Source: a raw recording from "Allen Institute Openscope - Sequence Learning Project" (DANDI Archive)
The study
Head-fixed mice on a running wheel passively watch three 2 s greyscale natural movie clips (A, B, C) while a multi-plane two-photon microscope images four visual cortical areas at two depths each. Random-order sessions come before and after training sessions with fixed A-B-C order. The collection was made to ask whether cortical neurons come to predict a learned sequence, and whether this is common to several areas.

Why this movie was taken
It is one unselected excerpt, possibly uneventful, of a training session (repeats 417-427 of 500, 42 min in; two earlier training sessions on record). Awake male mouse 684475, 107 days old, Cux2-CreERT2;Camk2a-tTA;Ai93: GCaMP6f in upper-layer excitatory neurons, brighter when a cell fires. Single plane, posteromedial visual cortex (PM), 170 µm deep. Left: fluorescence; right: dF/F, 0% (black) to +51% (white), against each pixel's median in this clip, so sustained activity and decreases are poorly shown. Clip 0-59.26 s, 142 frames about 0.42 s apart, each averaging 4 raw frames; 1.21 µm per pixel. Clip B is on at the start; C begins at 0.7 s, A at 2.8 s, B at 4.8 s, then one clip every 2 s in order. Mean running speed is 0 throughout. Smoothed; motion-corrected by the authors; flickering speckle is noise.

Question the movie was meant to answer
Which cells, if any, change brightness during the repeated sequence, when, and is there any consistent relation to clip A, B or C?

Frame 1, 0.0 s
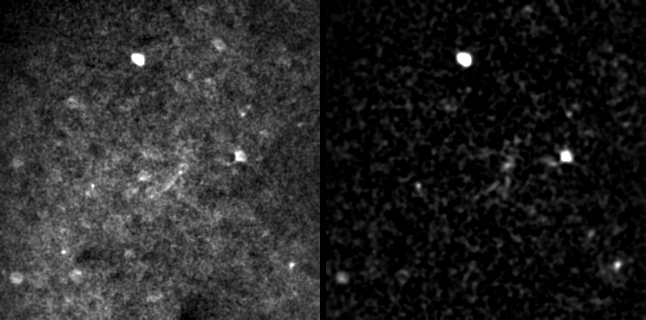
This is a population of upper-layer excitatory neurons in PM, a higher visual area that receives input from primary visual cortex and visual thalamus as well as feedback from other cortex. When one of these neurons fires, calcium enters through voltage-gated channels and GCaMP6f brightens quickly, then fades over several hundred milliseconds or longer after a burst. The signal therefore reports recent firing rather than single spikes, and it can outlast the clip that evoked it. Recurrent inhibition usually keeps layer 2/3 firing sparse. Repeating A-B-C asks whether particular cells lock to one clip or, with experience, come to anticipate the next.

Near the end of clip B, activity is sparse. Two soma-sized sources, one in the upper part of the field and one right of centre, are far above their own medians and saturate the dF/F scale, so both have probably just fired strongly. A cell at the lower left and a small spot at the lower right are more weakly elevated. The thin central process, probably a dendrite, shows clearly in fluorescence but only faintly in dF/F, so much of its brightness is baseline. Most other visible somata sit near baseline. One frame cannot tie these cells to B: firing could have begun earlier or be spontaneous in this stationary mouse. Recurrence at later B presentations is the test.

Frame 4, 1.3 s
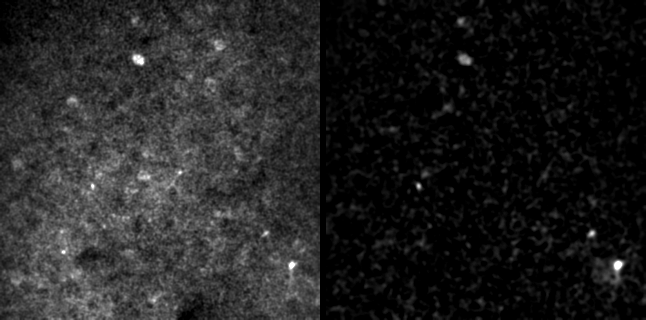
The population hands over from one small active set to another as B gives way to C. The two strongly active cells stop firing, or nearly so, and their GCaMP6f signals decay as calcium is pumped out and buffered. The right-of-centre cell is still saturated at 0.4 s, but fades by 0.8 s and is near its median by 1.3 s. The upper cell declines more slowly and remains modestly elevated. Both began to lose signal around the end of B, so they could be B-driven, but their onsets precede the clip.

At 0.8 s, right at the B-C switch, thin branching processes in the upper left light faintly for a single frame, probably part of one neuron's dendritic arbor.

The lower-right source, already up in late B, dims at 0.4 s, then brightens strongly at 0.8 s and holds, with a thin extension below it that is probably an attached neurite. A smaller neighbour brightens with it more weakly. This looks like renewed firing near C onset (0.7 s), but 0.42 s sampling cannot separate a fast visual response from anticipation or chance. The next C, at 6.8 s, will test it.

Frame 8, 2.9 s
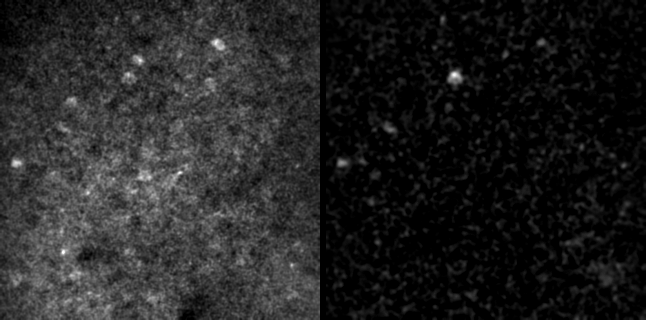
During C, firing passes through several separate cells in turn, each active for about a second or less. The lower-right source fades from 1.7 s and is almost at its median by 2.5 s. A soma above its smaller neighbour jumps to saturation at 1.7 s, then falls away by 2.5 s. Two cells at the left edge rise together at 1.7 s and peak around 2.1 s. The upper one stays saturated to 2.5 s, while the lower one, whose dim centre suggests a GCaMP-poor nucleus, fades sooner. An upper-left soma is weakly active over the same time. These staggered onsets, 1 s or more into C, would fit neurons driven by different moments or places in the movie, but spontaneous firing remains possible.

Two cells are active around the C-A switch (2.8 s). An upper-right soma rises from 2.1 s and peaks at 2.5 s, so its firing starts in C. A soma beside the earlier upper cell brightens only at 2.9 s, so close to the switch that late C, anticipation or a very early A response cannot be separated. If C drives the earlier order, it should recur about 7.7-8.1 s.

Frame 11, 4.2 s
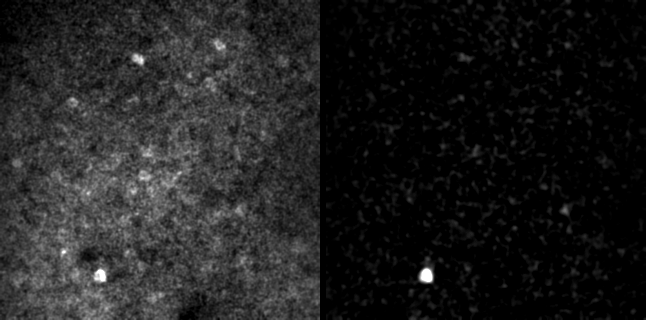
Early in A, several scattered PM neurons fire close together. Activity then narrows to one strongly firing cell, as expected if recurrent inhibition keeps the layer sparse. At 3.4 s, about 0.6 s into A, a cell in the right half is already near saturation and a central one rises more weakly. An upper-left soma peaks with them, but it had been weakly active since the middle of C, so A alone did not start it. The soma that rose at A onset is still elevated then, but is near its median by 3.8 s.

The right-hand cell stays saturated at 3.8 s and falls to a faint residue by 4.2 s, suggesting a short burst. A small spot at the right edge, probably a neurite, appears only at 3.8 s. The lower-left soma climbs from faint at 3.4 s to saturation at 4.2 s, a build-up that suggests repeated spiking.

These staggered times could reflect tuning to different moments of A, or spontaneous firing. The next A begins at 8.8 s, so A-locked cells should return around 9.4-10.2 s.

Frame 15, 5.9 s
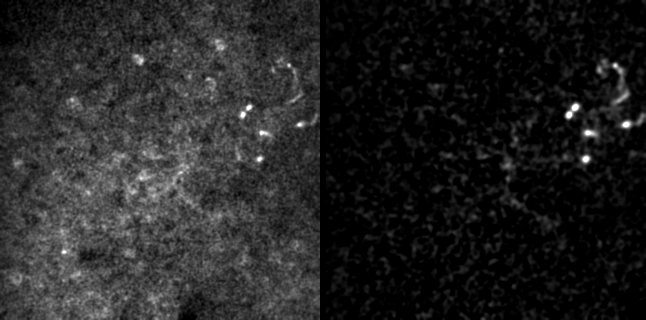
The plane stays nearly silent as A gives way to B at 4.8 s, then a group of neurites lights up together. The lower-left soma has lost most of its signal by 4.6 s, so its burst had ended before A did. A small spot left of centre brightens only at 5.0 s.

By 5.9 s, about 1.1 s into B, a curved process and several saturated spots, smaller than somata, appear in the upper right, none of them evident at 5.5 s. These are probably dendrites of one neuron, running within the plane or crossing it. Spikes spreading back from an out-of-plane soma could open calcium channels throughout the arbor; a dendritic calcium spike or active axons would look similar.

The central process and a branch below it also rise faintly, so a slight focal shift may contribute, though the nearby somata stay in place. If B drives this event, it should recur near 11.9 s.

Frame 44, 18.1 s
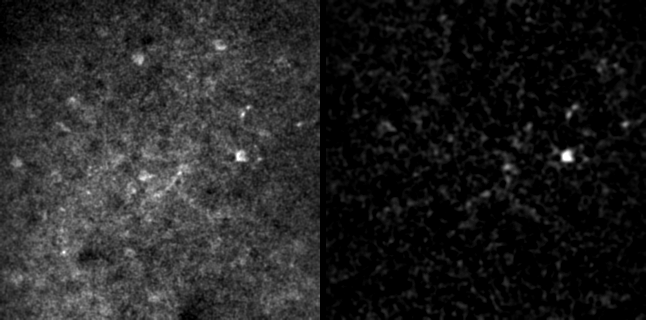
Several PM neurons now look locked to particular moments of the movie, because most of the earlier firing order returns on time. In C, the left-edge pair and the lower-right soma fire at about 8.0 s, where they were expected, and again more weakly near 14 s. An upper-right soma peaks at 8.8 s and is up from 13.9 s, 0.9 s before A, so A cannot start it. In A, the right-hand cell (9.7 and 15.6 s, 0.8-0.9 s in) precedes the lower-left soma (10.1 and 16.0 s) again.

The upper-right neurites saturate at 12.2 s, 1.4 s into B. The central process stays dark this time, so calcium entry explains them better than a focal shift. The upper-left branches flash at 6.7 and 12.6 s, 1.8-1.9 s into B, later than the neurites, so they probably belong to another neuron.

Responses still vary. The lower-right source seen at the first C onset skips the second and returns at 13.0 s. The lower left-edge cell is also strongly active at 11.8 s, in mid-B. At 18.1 s the neurites are only faintly raised, while the right-of-centre soma saturates, as it nearly did at 6.3 s. Fluctuating excitability or inhibition could explain this. Visual drive is the simplest reading; nothing here isolates prediction.

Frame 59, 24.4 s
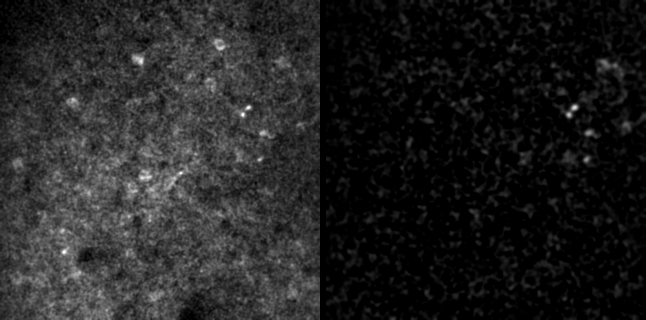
One PM neuron fires an unusually strong burst in C. The upper soma and its dendrites brighten together at 19.3 s, 0.5 s into C, probably as spikes spread back into the arbor and open calcium channels. By 19.8 s the dendrites have faded while the soma stays saturated until 20.2 s. Thin processes clear calcium faster in other work, helped by their high surface-to-volume ratio (PMC2034355), but their weaker signal also drops out sooner here. The cell nears its median by 22.3 s. It also burst 0.3 s into C at 7.1 s, but it was active in late B at the start and silent in the C at 12.8 s, so the burst does not establish C tuning.

Other cells keep their order. The upper-left branches flash at 18.5 s, 1.7 s into B. The lower-right soma saturates at 19.8 s, 1.0 s into C, again in its usual place. The soma beside the upper cell is up at 21.0 s, 0.2 s into A, the right-hand cell weakly at 21.4 s and a lower-left soma at 22.3 s; silence follows at 23.5 s, early in B. The upper-right neurites return at 24.4 s, 1.6 s into B, for the fourth B in a row, strengthening their link to B. The left-edge pair and the upper-right soma skip this cycle, so even recurrent responses can fail.

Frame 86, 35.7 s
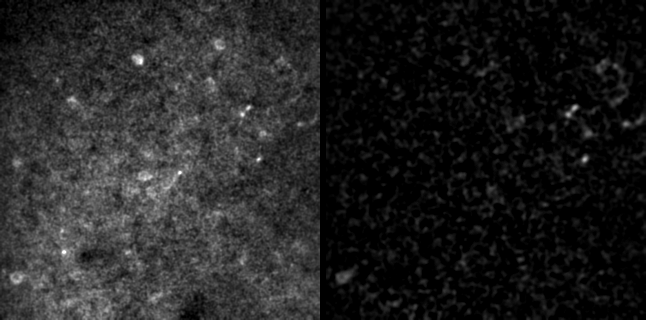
PM repeats most of its C-A-B order, and the upper-right neurites recur in the fifth and sixth B presentations, strengthening their link to B. They are dark at 29.8 s (1.0 s into B), saturated at 30.3 and 30.7 s, and moderately raised now, 0.9 s into the next B. With 0.42 s sampling, much of this spread in timing need not be biological. Branching processes in the upper left light at 24.8 and 30.7 s, again at the very end of B. They start after the neurites and had lit without them at 0.8 s, so a second neuron is more likely than the same cell. All are nearly dark by 31.1 s, as fast calcium clearance from thin neurites would allow.

In C, a soma near the top and one in the lower right peak together at 31.5 s, as they did at 13.4 s, and the upper left-edge cell fires 0.7-1.1 s in without its partner. The upper-right soma saturates at 26.9 and 32.8 s, the C-A switches, a return of the cell that was up there at 8.8 and 14.7 s. The soma beside the upper cell is a different neuron and follows it at 33.2 s, 0.4 s into A. A lower-left soma bursts at 28.2 and 34.0-34.5 s, 1.2-1.7 s into A, then silence returns at the switch. The lower-left edge soma is weakly active about 1 s into both B clips, as it was strongly at 11.8 s, but it also fired in earlier C clips, so its tuning is mixed.

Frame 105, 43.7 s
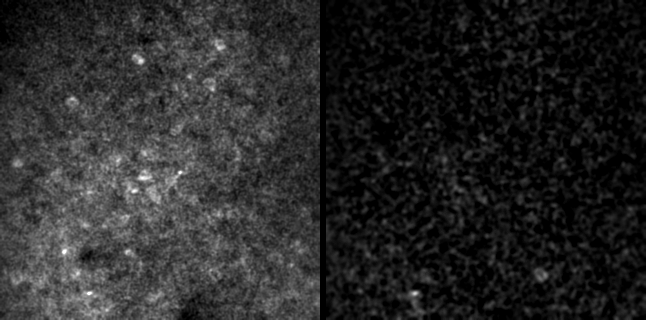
The B-linked neurites fire for the seventh B in a row, keeping them among the most reliable responses here. They are nearly dark at 41.6 s, saturate together at 42.0 s (1.2 s into B), and have almost gone by 42.9 s, when the upper-left branches peak. A diffuse glow among the neurites outlasts them, as an out-of-focus parent soma with slower calcium clearance might. The lower-left edge soma stays nearly dark in this B, which weakens it as a B candidate.

In C, a lower-right neuron fires strongly at 37.8 s. Its soma and radiating dendrites light together, as back-propagating spikes would produce. The compact neighbour that lights with it fired without it about 1 s into several earlier C clips, so it is probably a separate C-linked cell. The large neuron is dark 0.9 s into the next C, so C does not drive it reliably. The upper-right soma rises weakly at 38.2 s and saturates at 38.7 s, around the C-A switch (38.8 s). Its start in C favours late-C drive or anticipation over an A response.

In A, a right-edge source with a soma-like body and attached process is saturated from 39.5 to 40.3 s, its first strong burst. A left-side soma joins it 1.1 s into A, before near-silence returns early in B.

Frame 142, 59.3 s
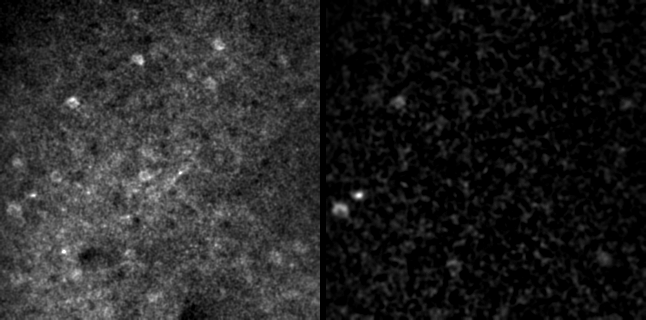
PM runs through its familiar order more than twice, and the B-linked neurites again give a clear lock to a clip. They saturate at 48.3 and 54.2 s (1.4-1.5 s into B), the eighth and ninth B in a row, and fade within 0.4 s. Each time, branching processes in the upper left appear as they fade (48.8 and 54.6 s). This repeated lag suggests a second neuron's arbor. A diffuse glow stays among the upper-right neurites to 55.5 s, as an out-of-focus parent soma might.

Most of C is almost silent at 55.5 and 56.3 s, and the cells active 1 s into C respond only weakly in this stretch. The end of C is different: the upper-right soma fires at every C-A switch. It is up at 50.0 s, 0.8 s before A, and saturated by 50.4 s and again by 56.7 s, so A cannot be what starts it. The soma beside the upper cell saturates later, at 57.2 s, 0.4 s into A. A lower-left soma then builds to a strong peak at 58.4 s, repeating its late-A burst.

A small left-side source begins in late A and is still active at 59.3 s, beside a left-edge soma that brightens through the A-B switch, so this switch is not silent. The recurrence fits stimulus drive with variable gain; a fixed order alone cannot reveal prediction.

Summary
PM upper-layer excitatory neurons fire sparsely, in brief bursts that GCaMP6f reports as a rapid rise and slower decay. Visual input and recurrent inhibition probably determine which few are active. Activity passed between small groups in an order that largely repeated with each A-B-C cycle, at variable strength. Upper-right neurites lit 0.9-1.5 s into all nine B clips that began in the movie (faintly at 18.1 s). Branches in the upper left followed about 1.6-2.1 s into B, clearly in nine of ten cycles and barely at 36.6 s. About 1 s into C, a lower-right soma fired in nine of ten presentations and an upper left-edge cell in seven, both weakening later. An upper-right soma fired in late C or at the C-A switch in nine of ten. In A, the soma beside the strongest upper cell rose first (0-0.6 s, weakly in some), then a right-hand cell (0.6-1.0 s, eight of ten), then a lower-left soma (about 1.2-1.7 s, nine of ten).

Other cells were not locked. The strongest upper soma fired in late B at 0 s and burst at 7.1 and 19.3 s, both 0.3-0.5 s into C, then never as strongly again.

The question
Largely answered for timing: at least six cells or arbors kept a consistent relation to one clip, far more than shuffled timing within cycles gives. Individual responses still failed or varied several-fold, as in V1, where movie-evoked episodes keep their time but change gain across weeks (PMC8397750). Fixed order alone confounds the current clip with elapsed time, the preceding clip and anticipation. A random-order recording of the same field two days later helps: what look like the same upper-right neurites and upper-left branches lit in all five B clips, after grey or C, and the three A-linked somata fired in all three A clips. Those responses therefore follow the clip, not its place in the sequence. The upper-right soma fired late in all six C clips there, with A never next, so it does not need A. A learned forecast triggered by C is not excluded, because that recording came after training. Learned prediction is not established.

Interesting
1. The B-linked neurites and the upper-left branches recur without an identified soma. Each surrounds a diffuse glow that outlasts its thin processes, which favours dendrites of two neurons just out of the plane over axons. I am confident of the recurrence, moderately confident of the identity. Tracing through a z-stack with simultaneous imaging of the parent somata would decide.

2. The strongest upper soma gives two bursts soon after C onset, then largely stops after 22 s. In the random-order recording what looks like the same cell fired in A, B and C clips, so its match with C here is probably chance or a brief change of excitability. Confidence is moderate. Comparing all 500 repeats with pupil size would test arousal.

3. A soma near the top and one in the lower right flash together at 13.4 and 31.5 s, 0.6-0.7 s into C; the top one is fainter near 1.3 and 43.3 s. They may share an input that often fails. Five days earlier, in a first training session, the top source also flashed 0.4-0.7 s into four C clips, but it was not seen in the later random-order recording. Confidence is moderate for C timing, low for why it fails. Following both cells across all sessions at matched depth would separate changed drive from a shifted plane.

